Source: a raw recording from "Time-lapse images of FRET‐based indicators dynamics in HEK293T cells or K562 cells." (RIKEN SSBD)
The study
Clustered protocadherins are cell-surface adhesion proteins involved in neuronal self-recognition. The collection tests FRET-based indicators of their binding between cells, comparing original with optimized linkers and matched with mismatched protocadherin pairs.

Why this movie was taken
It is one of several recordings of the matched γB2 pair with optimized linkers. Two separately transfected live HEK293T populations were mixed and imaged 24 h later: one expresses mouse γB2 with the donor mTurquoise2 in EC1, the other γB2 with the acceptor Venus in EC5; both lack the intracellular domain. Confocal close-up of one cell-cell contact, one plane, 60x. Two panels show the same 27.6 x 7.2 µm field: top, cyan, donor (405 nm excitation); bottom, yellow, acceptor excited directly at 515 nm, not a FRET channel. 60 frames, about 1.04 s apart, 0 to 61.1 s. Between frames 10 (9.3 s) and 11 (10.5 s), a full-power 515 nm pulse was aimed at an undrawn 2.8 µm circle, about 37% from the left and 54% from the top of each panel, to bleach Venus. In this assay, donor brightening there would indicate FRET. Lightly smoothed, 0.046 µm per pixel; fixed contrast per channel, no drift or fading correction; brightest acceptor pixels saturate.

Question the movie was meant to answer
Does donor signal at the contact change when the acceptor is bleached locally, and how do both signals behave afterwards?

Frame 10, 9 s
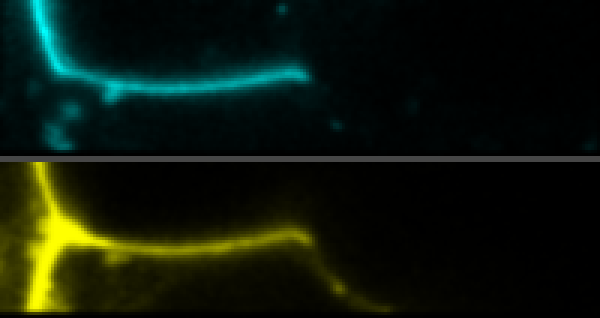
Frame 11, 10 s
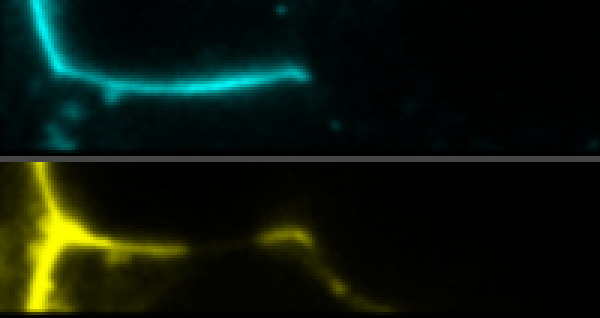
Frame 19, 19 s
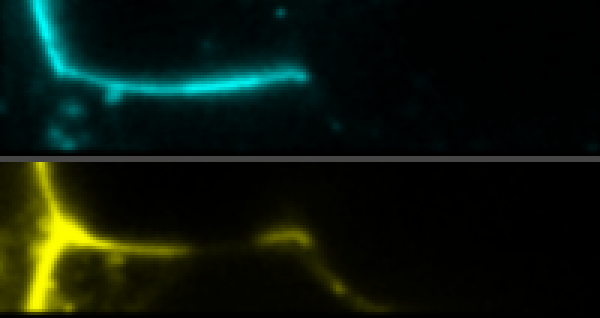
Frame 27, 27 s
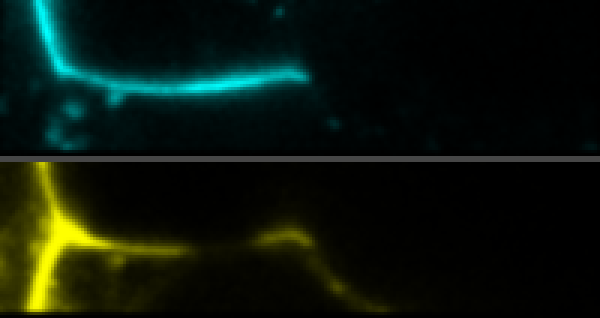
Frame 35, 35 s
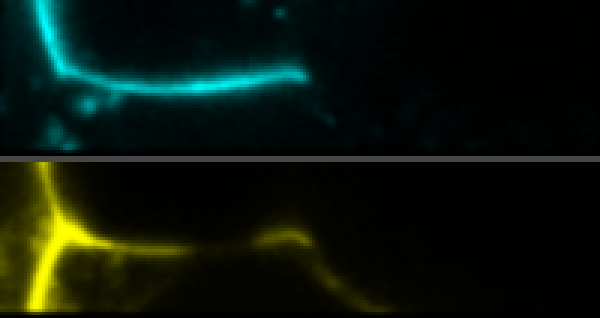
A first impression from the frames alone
Donor gain rises more steeply than Venus loss, hinting that each donor feels several acceptors. Three levels of Venus loss occur on one contact. Stray light removed about 13% and the donor gained 2-3%. Imaging removed somewhat under half and the donor gained about 15%. The pulse removed about 90% and the donor gained about 48%. One donor with one acceptor should give a straight line, predicting roughly 7% and 24% for the two milder losses. The measured values fall below that and bend upward. A donor sharing its energy among several nearby acceptors, as in a packed γB2 array, predicts such a bend: with a summed transfer rate near half the donor's own decay rate, the gains come out at about 4-5%, 17-18% and 43%. Donor bleaching is a weak explanation, because donor in the gap fell only from about 48% to 46% above baseline over 51 s. A cyan Venus photoproduct made only by the strong pulse could also bend the curve. The numbers come from the notes; the model is inference.

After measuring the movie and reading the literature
Donor gain lags mild Venus loss
In 4 of 5 measurable protocadherin contacts, including this one, the donor brightened less than proportionally where Venus was only partly bleached, but the lag was also present in the only measurable weak-FRET contact and absent in one strong-FRET contact, so these movies cannot show that each donor feels several acceptors.

What could not be tested comes first: no donor-only, mismatched or acceptor-diluted contact, no lifetime and no graded bleach of one spot was available. The cause of the bend is therefore open.

A donor with at most one acceptor should brighten in proportion to the acceptors lost. A donor served by several should brighten slowly, then steeply. At this contact the relation is bent. The pulse removed 90% of Venus and raised donor 56%. Imaging alone left flank Venus at 46-53%, with donor up 14-24% (17); after fade correction, the flanks gained 20% and 17% where a straight line predicts 27-29% (20). The stray-light step is too noisy to count (17).

The first reader's model does fit: chi2 1.19 against 1.79 for one shared straight line. But straight lines with a different FRET level in each stretch fit equally well (1.15), and FRET does vary within the bleached stretch (18). Uneven FRET is not the whole story: the same gap columns responded weakly before the pulse (0.16±0.14 against 0.64), as in two other movies but not a third (36).

Across movies, early bleach-edge gain lagged in 4 of 5 measurable contacts: 0.68 of linear here, 0.69, 0.70 and 0.48, with 1.00 in the fifth (36). Uniform acceptor sharing predicts the lag should fade as FRET weakens, to 0.93 in the weak-FRET contact, which instead gave 0.48. That argument rests on one weak contact, and by frames 21-30 its interval includes the model. One strong contact lost its lag by then too (0.96). In the three lagging strong contacts the early lag is compatible with sharing. Two contacts fit a line better over time (15). The evidence leans against uniform sharing but does not exclude it, and a mixture of dense arrays and unpaired donors remains possible.

A cyan Venus product was not seen: an acceptor-only border gained about 1-2% of the Venus lost, though only a quarter was bleached there (18); strongly bleached low-donor pixels in the same movie also did not gain (16). Donor photoactivation of 10-15% is published for CFP and Cerulean (37) and would be large enough; the source paper's mismatched pairs, reported without FRET, argue against it (28). Different blur in the two channels at the edge could also contribute.

The source paper, PMC8593154, reports the full pulse only (22, 28, 29). Graded bleaching with an expected linear relation was used for APPL proteins in PMC2930004 (38), and the one-acceptor condition is stated in PMC2571114 (32). Ordered arrays of γB4 lacking its intracellular domain (30) make packing plausible. What is left as new is a modest, unexplained non-linearity.

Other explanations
1. Several acceptors per donor (first reader), any form: about 22%. For: shared-parameter fit in main; early edge lag in three strong contacts near the curve; γB4 without its intracellular domain forms ordered arrays. Against: one weak-FRET contact lags more than predicted, one strong contact not at all, two contacts fit a line better in time. A mixture of rare dense arrays and many unpaired donors could bend a weak-FRET contact and is not excluded.
2. Uneven one-to-one FRET along the contact: about 30%. For: fits main as well as the curve; gain varies inside the gap. Against: within the same gap columns the pre-pulse slope is below the pulse slope in main (0.16±0.14 v 0.64), 190214_10 (0.25±0.07 v 0.65, partly its fast donor fading) and 190214_06 (0.06±0.14 v 0.38), which location cannot explain; not in 190220_05 (0.75±0.13 v 0.67); 190214_09 uninformative.
3. Donor photoactivation by the 515 nm pulse: about 15%. For: 10-15% published for CFP and Cerulean, enough to bring the pulse slope to the flank value. Against: the paper says mismatched pairs did not exhibit FRET. No donor-only border was measurable here.
4. Cyan Venus photoproduct: under 5%. In Pre 190220_07 an acceptor-only border lost 45 of 167 units and gained 0.39±0.10 (second selection: 40 lost, 0.78±0.06), so about 1-2%, but at only about a quarter loss; strongly bleached low-donor pixels there gained 0.11±0.19 for 22 lost. Falling donor in that movie could hide a small gain. In Pre 190214_09 the total donor/Venus ratio, FRET included, was 0.127. Display scales may differ between movies.
5. Donor fading: 2-3% in main, too small; about 11% in 190214_10, where correction brings the flank near the line (1.265 v 1.291).

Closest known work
Nearest: PMC2930004 (APPL BAR domains), opened: 19 bleach steps, FRET plotted against Venus-type (YFP) loss, linear relation expected and used; no photoconversion seen. Same kind of plot; different proteins.
PMC2571114 (AccPbFRET), opened: citing van Munster et al., proportionality holds only with no more than one acceptor per donor; lists photoproduct, donor bleaching and registration errors.
PMC8593154, opened: source of the assay; full-pulse gain only.
PMC3072413, opened: CFP/Cerulean brighten 10-15% under YFP excitation; mTurquoise2 not seen in passages read.
PMC11830823, opened: γB4 without intracellular domain forms zigzag arrays; another isoform, no FRET.
PMC8160235, opened: acceptor bleaching plus FLIM; no graded curve in passages read.
Left as new: only the measurement of a sub-linear relation at γB2 contacts; the principle is known and the cause is open.

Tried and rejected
Shared line, summed-rate, two-acceptor and location-specific fits (15); per-segment fits (17); edge exponents with synthetic controls (19, 27); lateral shift, box width and background variants (15, 27); acceptor-only photoproduct search (16, 18; low-donor pixels beside the contact in other movies are contaminated by contact blur); donor-fade correction from the gap (20; meaningless for Pre 190220_07). Vertical ridge registration donor v Venus within 0.4 raw px (18); horizontal registration was tested only by shifting. The gain profile in main is narrower than the Venus-loss profile by 0.7 px (left) and 1.3 px (right) at half height (18), more than I would expect from the summed-rate curve and unexplained. The 190214_06 flank is disturbed by a vesicle, so its time course was not used. Printed output of checks was cut for Pre 190214_09; its edge results come from 19, 27 and 36. Its flank time course was too weak to separate models (20).

Processing: files are display-scaled, smoothed, single-plane. Equal blur cannot bend a uniform linear relation, but different blur or optical sections in the two channels at the edge could. Many Venus pixels are clipped to zero (39% of pixels in main), which could bias residual Venus in the gap slightly.

